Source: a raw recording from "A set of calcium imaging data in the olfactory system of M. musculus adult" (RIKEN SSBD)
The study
The authors use in vivo two-photon GCaMP imaging at several levels of the adult mouse olfactory system (sensory neuron cell bodies, their axon terminals in olfactory bulb glomeruli, mitral/tufted cells) to compare activity during nasal airflow and during odors.

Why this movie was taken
It is one trial (field anterior3, trial 4, airflow rate 100, probably mL/min) of a series repeating several airflow rates (50, 100, 200 and 300 among the listed files) in the same named field. It was not chosen for what it shows and may be uneventful. GCaMP (variant not recorded) reports calcium in olfactory sensory neuron axon terminals in glomeruli. Both panels show the same 509 x 509 µm field, 1.99 µm per pixel. Left: fluorescence, gray, fixed contrast. Right: dF/F against the mean of 0-9 s; black no change, red +12%, yellow +32%, white +60% or more, blue -10%, cyan -20%. 104 frames, 0.429 s apart, 0.0-44.2 s, as a 3-frame running mean. Airflow times are not recorded; onset near 13 s is inferred from other sampled trials, and the offset is unknown. There is no breathing trace and no motion or bleaching correction; the detector offset is not subtracted. Single sniffs cannot be resolved, and fast flicker or banding may be aliasing.

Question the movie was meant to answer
Does calcium in sensory axon terminals change with nasal airflow at this rate, and if so when and in which glomeruli?

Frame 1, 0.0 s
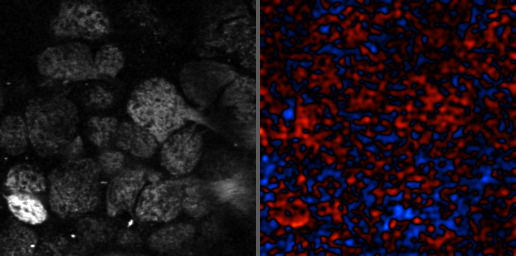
The glomerular layer of the olfactory bulb is where olfactory sensory axons end, and here GCaMP sits inside those axons. Axons from neurons expressing the same odorant receptor generally converge on the same few glomeruli, so each rounded neuropil island, roughly 40-120 µm across, probably represents one receptor type. Tapering and fanned bundles joining some glomeruli are probably incoming axon fascicles. The dark gaps are likely unlabelled periglomerular cells, vessels and other tissue.

Normally, odor binding in the nose raises cAMP, opens cation channels and drives spikes. At the terminals, spikes open calcium channels, and the calcium entry triggers glutamate release onto mitral, tufted and periglomerular cells. In other work, many sensory neurons also respond to mechanical pressure through the same cAMP cascade, and airflow alone excited about half of the glomeruli (PMC13116878). This trial tests that.

For now the terminals appear to be at baseline. dF/F is a fine mosaic of small rises and falls that mostly ignores glomerular borders, as expected from noise in dim tissue. The brightest glomerulus shows only a faint crescent of increase along its edge, which slight tissue movement could produce. Its high resting fluorescence could reflect more GCaMP, denser axons or higher resting calcium, and is not by itself evidence of a response.

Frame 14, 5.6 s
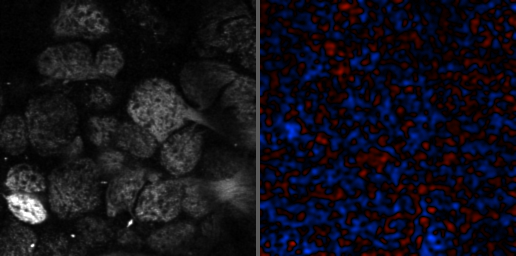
The sensory axon terminals stay at rest: no glomerulus shows a clear calcium rise, and the small changes remain close to the noise. This is expected if the neurons are getting no added airflow yet. Any spontaneous firing, which these neurons commonly show in other work, would be spread over many unsynchronized axons and averaged into the resting signal.

The crescent on the brightest glomerulus fades within about 2 s while its interior stays flat, which supports slight tissue movement over a calcium response. Around 3.9 s a weak rise spans several neighbouring glomeruli and the gaps between them, then disappears. Terminals sorted by receptor should not respond as a band, so movement, blood flow or aliased breathing is likelier. The slight overall tilt from rises to falls also ignores glomerular borders, probably reflecting bleaching or focus drift.

One small central glomerulus looks faintly raised at 4.7-5.6 s, but frame averaging links those moments, so this is not yet an event.

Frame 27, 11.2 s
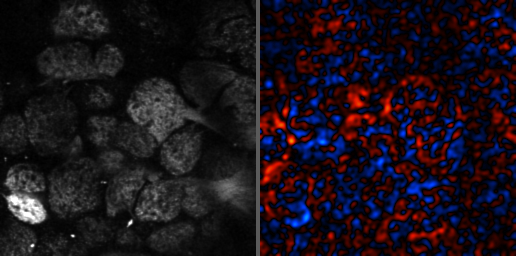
The sensory terminals still show no convincing calcium response; instead, the bulb itself appears to have shifted slightly. From 8.6 s, and clearly by 9.4 s, fluorescence rises along the upper-left margins of several glomeruli, including the large one with the tapering axon bundle, and falls along the lower-right margin of the brightest. Mixed rises and falls also fill the large glomerulus, as expected if its axon-rich and axon-poor patches were displaced. Calcium entry should instead raise a glomerulus across its interior.

The pattern lasts to 11.2 s, so the tissue probably settled in a new position, perhaps after a postural change or a slow pressure or blood-volume change. It also precedes the inferred airflow onset, though that time is uncertain.

One small, dim glomerulus beside the large one is raised across much of its area from 8.6 s. A weak calcium rise is possible, but it begins with the shift. The faint central rise at 4.7-5.6 s faded by 6.4 s, so it was not an event.

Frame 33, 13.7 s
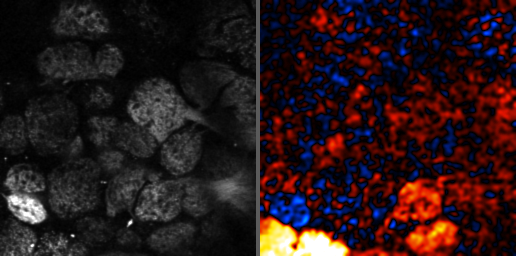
Sensory axons in a few glomeruli now take up calcium, the first convincing response of the trial. Two dim glomeruli at the field's lower-left edge start rising by 13.3 s; by 13.7 s the one along the edge exceeds +60% over most of its area and the corner one reaches about +40%, when two more, to one side of the thin dark gap, reach roughly +10-20%. The rise fills each glomerulus and stops at its border, unlike the earlier margin shifts, which are now fading. Frame averaging blurs the exact onset.

Near-synchronous firing of many axons, opening their terminal calcium channels, would explain this. The timing fits the inferred airflow onset, and the selectivity suggests that receptor identity sets sensitivity. Pressure-evoked cAMP signaling is possible, but so is an odor trace in the air.

The brightest glomerulus instead dips across its interior, by about 5%. Reduced firing or presynaptic inhibition by periglomerular cells could do this, but so could a focus change. The weak, diffuse rise around the large glomerulus crosses borders, so it remains ambiguous.

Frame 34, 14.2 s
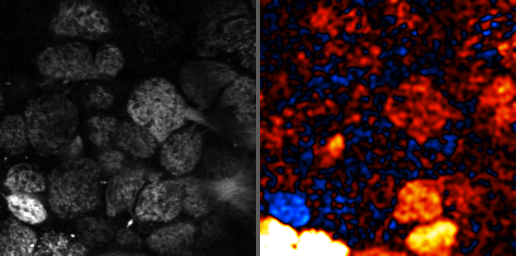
The response is strengthening and spreading to more glomeruli, so receptor-defined groups of axons are now taking up calcium to different degrees. The two lower-left glomeruli pass the +60% dF/F ceiling, but their raw fluorescence shows that growth continues, to roughly +125% along the edge and +75% in the corner. The pair by the thin dark gap climbs to about +20-35%. A small wedge-shaped glomerulus tucked against the large dim one on the left and one at the right edge reach roughly +15-20%.

The large glomerulus with the tapering bundle rises about 7%; its rise, ambiguous at 13.7 s, now fills its outline while the surround stays mixed, so a weak calcium response is likelier. Lower sensitivity, or fewer recruited axons, could make these later responders appear delayed, though noise and frame averaging also hide small early rises.

The brightest glomerulus dips slightly further, to about -8%, throughout its interior and within its border. This favours a real fall in terminal calcium, perhaps from less spontaneous firing, GABA from periglomerular cells, or dopamine, which short axon cells release (PMC7304284). A focus change remains possible.

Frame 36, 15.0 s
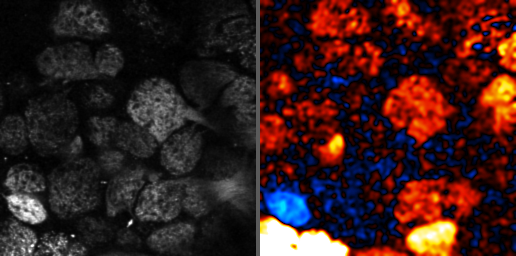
The most strongly driven sensory axons have already passed their calcium peak, while weaker groups are still gaining. The lower-left pair still fills the dF/F ceiling, but its raw fluorescence peaks at 14.6 s, near +150% in the edge glomerulus and +100% in the corner one, and the edge one is already falling. The glomerulus bordering the thin dark gap drops from about +20% to +12%, while its partner below has just peaked near +45% and the wedge near +30%. A short opening burst of firing, sensory adaptation or GABAergic presynaptic inhibition could explain such early declines; known adaptation includes calcium-calmodulin feedback on the cAMP-gated channels.

The right-edge glomerulus climbs to about +25-30%, another above it joins near +20%, and rises of about 10% fill glomeruli at the top and left. The large glomerulus reaches about +12% across its interior, strengthening the case for a real response. These slower rises probably reflect gradual recruitment of less sensitive axons.

The brightest glomerulus deepens to roughly -15%, within its border. Its dim neighbour falls by only about 2%, so the suppression is mostly confined to one receptor-defined group, though a small focus change is not excluded.

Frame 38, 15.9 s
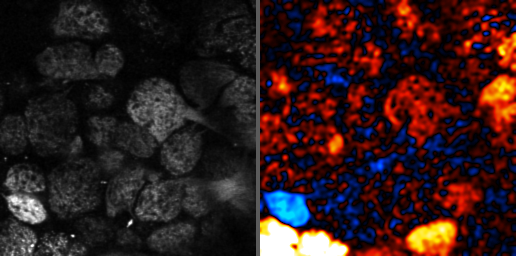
Most activated sensory axon groups are now losing calcium, and the strongest are losing it fastest. The lower-left pair still looks saturated in dF/F, but its raw fluorescence falls from about +130% to +90% in the edge glomerulus and from about +100% to +75% in the corner one. The glomerulus by the thin dark gap falls from about +12% to near baseline, although the small one adjoining it keeps roughly +10%. Its partner below slips to about +30%, the wedge fades to about +20%, and the top glomerulus becomes patchy. The right-edge glomerulus is nearly steady.

Firing has probably dropped after an opening burst, letting pumps and exchangers clear terminal calcium. Adaptation, presynaptic inhibition or weakening airflow could each do this, but the uneven decay means a shared stimulus change cannot be the whole explanation.

The large glomerulus also weakens, so the gradual recruitment suggested earlier did not continue. A crescent on its margin beside a lost interior patch suggests slight movement contributes.

The brightest glomerulus deepens slightly to about -17% while the fall in its dim neighbour stays near 1%, favouring glomerulus-specific suppression over a broad focus change.

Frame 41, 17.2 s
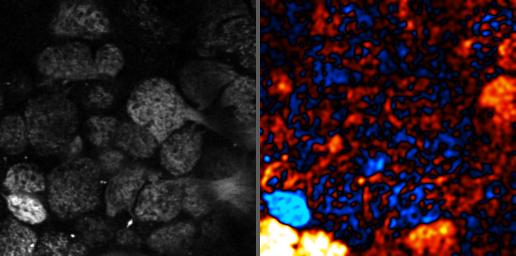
Terminal calcium keeps falling in the activated sensory axon groups, so much of the response was an opening transient. The lower-left pair fades most: raw fluorescence drops to about +60% in both, less than half of the edge glomerulus's peak, and parts of each now sit below the dF/F ceiling. The glomerulus below the thin dark gap slips from about +30% to under +20%, the right-edge one to about +17%, and the wedge to about +14%. This fits clearance outpacing entry as firing adapts or terminals are inhibited.

The large glomerulus loses its interior rise, leaving a marginal crescent. With a new bright point beside resting puncta and thin streaks nearby, this points to a small tissue shift, about half a micrometre, on top of the decay.

The brightest glomerulus deepens to nearly -20%, evenly within its border, while its neighbours' responses wane. Inhibition spreading from those neighbours is a poor fit, because GABA-B inhibition of these terminals is thought to act largely within a glomerulus (PMC7335155). Less tonic firing in its own axons is likelier, perhaps because airflow flushes away an odor that kept them active. A small dim central glomerulus dips about 7%, but it dipped nearly as much just before the response, so drift is likelier there.

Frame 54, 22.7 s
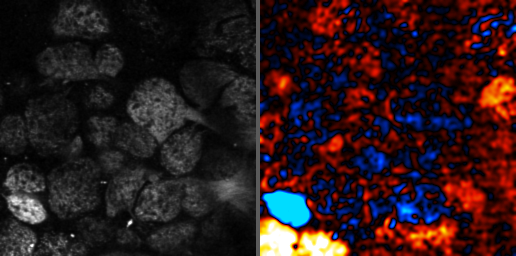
The sensory axons settle into a sustained, mixed state, with some held above baseline and others below it. The lower-left pair levels off at about +50-60% from 17.6 s, well below its early peak, so calcium entry and clearance now balance there. The right-edge glomerulus sags to about +14% near 19-20 s, then regains +20%, and the partner below the thin dark gap stops declining near +10-15%. Ongoing firing at an adapted rate would explain these plateaus, suggesting that the stimulus persists.

The glomerulus beside that gap, an early responder, now dips about 4-6%, as it also does in repeat trials at this rate. Adaptation that lowers spontaneous firing, or GABAergic presynaptic inhibition, could produce this undershoot. The small one adjoining it regains roughly +8%, but repeat trials lack this rise, so drift may contribute. A broader dip near 19-20 s crosses borders and largely reverses, so drift or blood flow is likely.

The brightest glomerulus passes the -20% floor; its raw fluorescence keeps falling slowly to about -25%. The small central glomerulus fluctuates between about -4 and -8%, little beyond its dip before the response, so suppression there is unproven.

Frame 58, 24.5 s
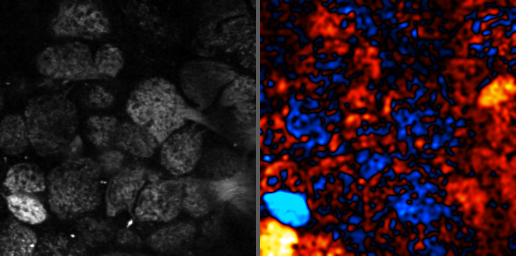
The most strongly activated sensory axons are now releasing their calcium load, probably because the drive that kept them firing has ended. The lower-left pair leaves its plateau: from about 23.2 s the edge glomerulus falls to roughly +10% by 24.5 s, while the corner one slips more slowly to about +40%. The glomerulus below the thin dark gap returns close to baseline over the same interval. Such a fall in all three about 10 s after onset fits airflow stopping near 23 s, with terminal calcium channels closing and pumps and exchangers clearing the excess. Late adaptation is unlikely, because repeat trials at this and other rates fall at nearly the same moment.

The right-edge glomerulus still holds near +20%, so its axons may keep firing or clear calcium more slowly. The brightest glomerulus stays below the -20% floor, but its raw fluorescence has turned from about -25% to -21%, so its recovery also begins as the drive ends. The dips beside the gap and in the small central glomerulus persist. Slow disinhibition or delayed return of spontaneous firing could explain the former.

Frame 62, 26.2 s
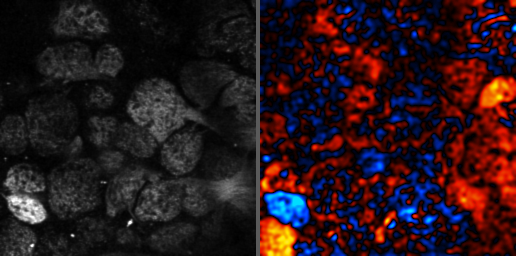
The suppressed axons in the brightest glomerulus are regaining terminal calcium while the activated ones keep losing it, as expected if both responses were driven by a stimulus that has now ended. The brightest glomerulus emerges from its -20% floor after 24.9 s and reaches about -13%, although its raw fluorescence has been climbing since about 23.6 s, when its neighbours began to fall. Returning spontaneous firing or fading presynaptic inhibition could explain this; the recovery starts together with the neighbours' decline but proceeds more slowly than in the edge glomerulus. Meanwhile the corner glomerulus decays to about +25%, and its former partner reaches baseline, consistent with continued calcium clearance.

The right-edge glomerulus still holds near +20% over most of its area, so stimulus offset alone does not explain its course; persistent firing or drift could contribute. A weak rise of about 5% spreading around it crosses glomerular borders, favouring drift or blood flow. The dip beside the thin gap turns patchy, and paired rises and falls at a nearby bright spot indicate slight movement. The small central glomerulus remains near -5%.

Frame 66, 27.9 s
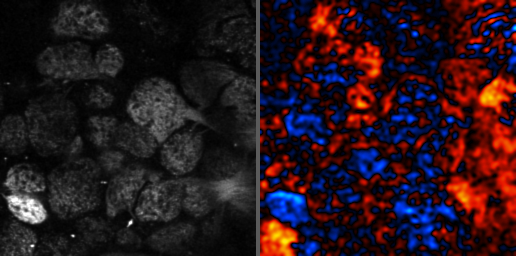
The axons of the brightest glomerulus keep regaining terminal calcium: the fall eases to roughly -7% across the interior, with the upper margin lagging. This steady relaxation, over several seconds, fits spontaneous firing returning or presynaptic inhibition wearing off. The corner glomerulus decays only slowly, from about +24% to +20%, so either some of its axons still fire, residual odor remains, or calcium clearance is slow there.

A large dim glomerulus on the left dips about 2% from 27.0 s, over part of its area. This is too small to call suppression, and weak rises strengthen at the same time in the top glomeruli and a small ring-like one below them, while a broad rise on the right still crosses borders. Slow drift or blood flow probably explains much of this. The right-edge glomerulus stays near +20% over most of its area but turns patchy, while its outer part has returned close to baseline. The small central glomerulus remains near -5%.

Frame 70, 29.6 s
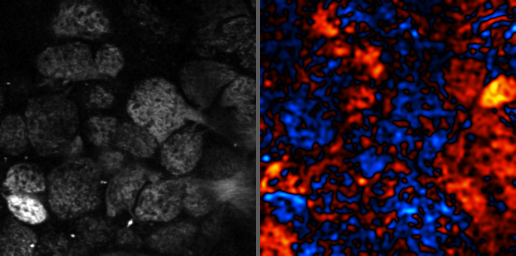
The axons of the brightest glomerulus continue their slow return toward resting calcium, with much of the interior now near -5%. Its upper margin stays lower as a sharp band, while the bright glomerulus just above gains a patchy rise and small bright spots between them show paired rises and falls. A tissue shift would explain this pairing, so the lagging margin noted at 27.9 s is probably displacement rather than slower recovery of those axons.

The corner glomerulus falls to roughly +12%, so calcium clearance is probably still finishing there after the drive ended. The right-edge glomerulus instead fills in evenly at about +20-25%, making persistent or renewed firing more plausible, though the broad rise of about 5% beside it still suggests drift.

The large dim glomerulus on the left now dips about 3% across most of its area, and the tapering-bundle one by about 2%. Late suppression is possible, but changes this small could equally be bleaching or drift. The small central glomerulus remains near -7%.

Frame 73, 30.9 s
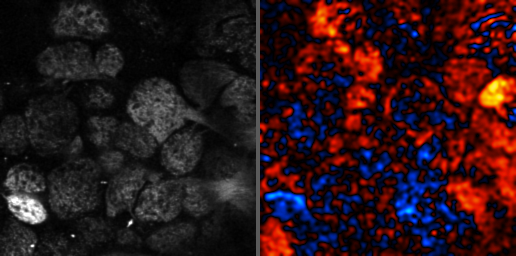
The axons show no clear new response; instead, a weak upward shift of 1-2% spreads through much of the upper field, crossing glomeruli and the tissue between them. As it spreads, the dips in the large dim left glomerulus and the tapering-bundle one break up within about 1 s, so the late suppression considered at 29.6 s was probably mostly drift, blood-volume change or slow breathing-related movement. A thin rise along the tapering-bundle glomerulus's margin, with paired streaks of rise and fall at the edge of the oval one below it, supports displacement.

The small central glomerulus's dip turns patchy over the same period, so its apparent recovery may share this cause. The brightest glomerulus holds near -5%, apart from the lower band on its upper margin, while the rise just above it weakens, so suppression and displacement still overlap there. The corner glomerulus stays near +11%. The right-edge one rises slightly to about +25%, evenly and well above its surroundings, so sustained terminal calcium remains plausible, though the shift inflates its size.

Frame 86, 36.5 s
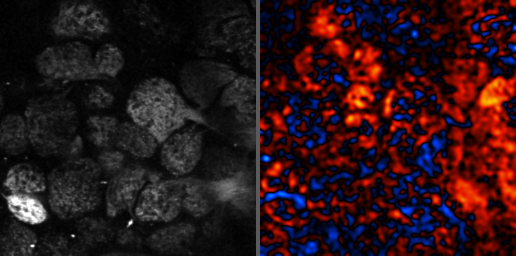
The last of the strongly driven axons clear their excess calcium, and most suppressed ones return to rest. The corner glomerulus falls from about +11% to near baseline by about 35 s, roughly 12 s after its decline began. GCaMP unbinding alone would probably be quicker, and its partner cleared within about 3 s, so lingering odor, tapering firing or slow clearance may have prolonged it. The brightest glomerulus regains baseline across most of its interior, leaving a thin band along its upper margin that is probably displacement. The undershoot beside the thin dark gap also breaks up, as expected if spontaneous firing returns or inhibition wanes.

The small central glomerulus dips only about 4-5% from 31.8 to 34.8 s before weakening, within its usual fluctuation.

The right-edge glomerulus eases to about +15-20%, so its axons may hold extra calcium, although the broad rise beside it, about 6%, means drift contributes. The small ring-like glomerulus brightens to about +15%, but the tapering-bundle glomerulus's marginal crescent reappears alongside, so movement is likelier than new firing.

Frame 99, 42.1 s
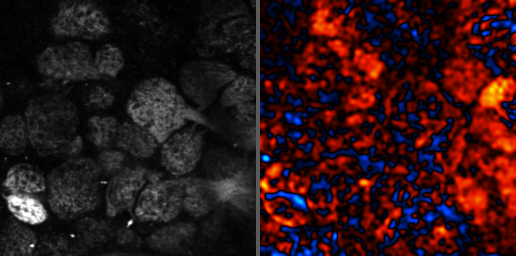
Most sensory axons are now back near resting calcium, and no new response fills a glomerulus; the remaining changes look mostly like tissue displacement. The brightest glomerulus stays near baseline inside, so its recovery has held. By 39.5 s its lower margin forms a raised rim while the band along its upper margin persists, as expected from a small lateral or focal shift. The bright neighbour above gains a patchy rise that peaks near 37.3 s and again at 40.3-41.2 s. Because it waxes and wanes beside those displaced edges, movement is likelier than renewed firing.

The right-edge glomerulus stays near +15-20%, so the easing noted at 36.5 s did not continue. Its axons may fire above their early baseline, but the fan-shaped bundle and tissue beside it are also raised by about 5-8%, so drift probably contributes. The small central glomerulus dips about 6% at 37.3-38.2 s, then turns patchy, so lasting suppression there is uncertain. The ring-like glomerulus weakens to about +10%.

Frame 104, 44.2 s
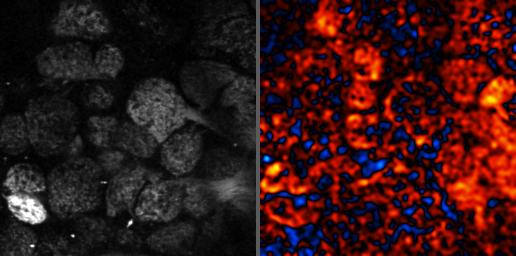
The sensory axons end the trial largely at rest, with no new calcium response. The brightest glomerulus holds near baseline inside while its upper band and lower rim persist, and the glomerulus below the ring-like one gains a raised rim around a flatter centre. Such edge patterns favour residual displacement over firing.

The small central glomerulus sits about 4% below baseline, within its earlier fluctuation, so lasting suppression there is unsupported. The right-edge glomerulus stays near +20%, above the broad rise of about 8% that crosses borders beside it, so drift explains part of it and lasting calcium entry remains possible.

Overall, terminal calcium did change near the inferred airflow onset: a few glomeruli rose strongly from about 13.3 s and peaked near 14.6 s, others rose moderately, and the brightest fell. Much of the excitation faded within about 3 s, and the remaining plateau and the suppression mostly reversed after about 23 s. That selectivity suggests receptor-dependent sensitivity, but without airflow times or an odor control this trial cannot separate pressure from odor traces, or inhibition from reduced firing.

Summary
Olfactory sensory axons converge by odorant receptor onto glomeruli, where firing opens terminal calcium channels and drives transmitter release; GCaMP reports that calcium. Until about 13 s the axons stayed near baseline apart from small tissue shifts. From 13.3 s two dim lower-left glomeruli took up calcium strongly, peaking at 14.6 s near +150% and +100% by raw fluorescence, above the dF/F ceiling. By 14.2-15.0 s several others had risen more modestly, while the brightest glomerulus fell. Most of the excitation then faded: by 17.2 s the lower-left pair was down to about +60%, where it levelled off, and the glomerulus beside the thin dark gap was back at baseline and later undershot slightly. The brightest sank to about -25% by 23.2 s. From about 23.2 s the pair lost calcium, probably because drive ended and pumps and exchangers cleared it; one reached baseline by about 26 s, the corner one only by about 35 s. The brightest began recovering at about 23.6 s and was near baseline by 36.5 s. Late changes were mostly drift, although the right-edge glomerulus stayed elevated.

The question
The movie answers partly. Terminal calcium clearly changed in selected glomeruli: flat at 0-11.2 s, then near-synchronous at 13.3-14.2 s, with border-respecting rises and one fall that tissue shift, under 1 µm, explains poorly. The lower-left pair responded most, followed by the glomerulus below the thin dark gap, the small wedge, the right-edge glomerulus and the one beside the gap; many glomeruli showed no clear response. Two other trials at 100, and one each at 50, 200 and 300, begin at the same time, in the same glomeruli and with the same suppressed one, and fall together near 23-24 s, so a spontaneous event is very unlikely and an imposed stimulus lasting about 10 s is likely. The plateau grew with rate (about +13, +60, +125 and +125% in the lower-left edge glomerulus at 50, 100, 200 and 300), while its first peak changed little (about +150 to +180%). Attribution to airflow still rests on unrecorded times, and an odor trace carried by the air is not excluded.

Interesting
1. The glomerulus brightest at rest was suppressed while the dim pair beside it was strongly excited. The fall kept deepening while its neighbours' responses waned, and across the sampled trials it grew with rate, from about -20% at 50 to -38% at 300. Its axons may fire tonically and be silenced, or be inhibited presynaptically, though GABA-B inhibition of these terminals is thought to be largely intraglomerular (PMC7335155). I am confident of the fall, less so of its cause. GABA-B and D2 blockers, with sensory neuron recordings in the nose, would separate these.

2. Time courses differed between glomeruli: a transient with undershoot, a peak that relaxed to a plateau, and decay after 23 s over about 3 s in one of the pair but about 12 s in the other. Repeat trials show the same fast and slow decays, so adaptation, firing or calcium handling probably differs by receptor type. Confidence is fairly high for the large responses, low for changes under about 5%. Recordings from the same receptor types in the nose would show whether firing itself differs.

3. The right-edge glomerulus stayed near +15-25% to 44.2 s. In this trial the surrounding tissue also rose, by up to about 8%, but repeat trials with flat surroundings still end about +10% there, so part of it is probably real. Its axons could keep firing after the stimulus, or clear calcium slowly; confidence is moderate. Motion correction, a calcium-insensitive reference fluorophore and no-airflow trials would decide.

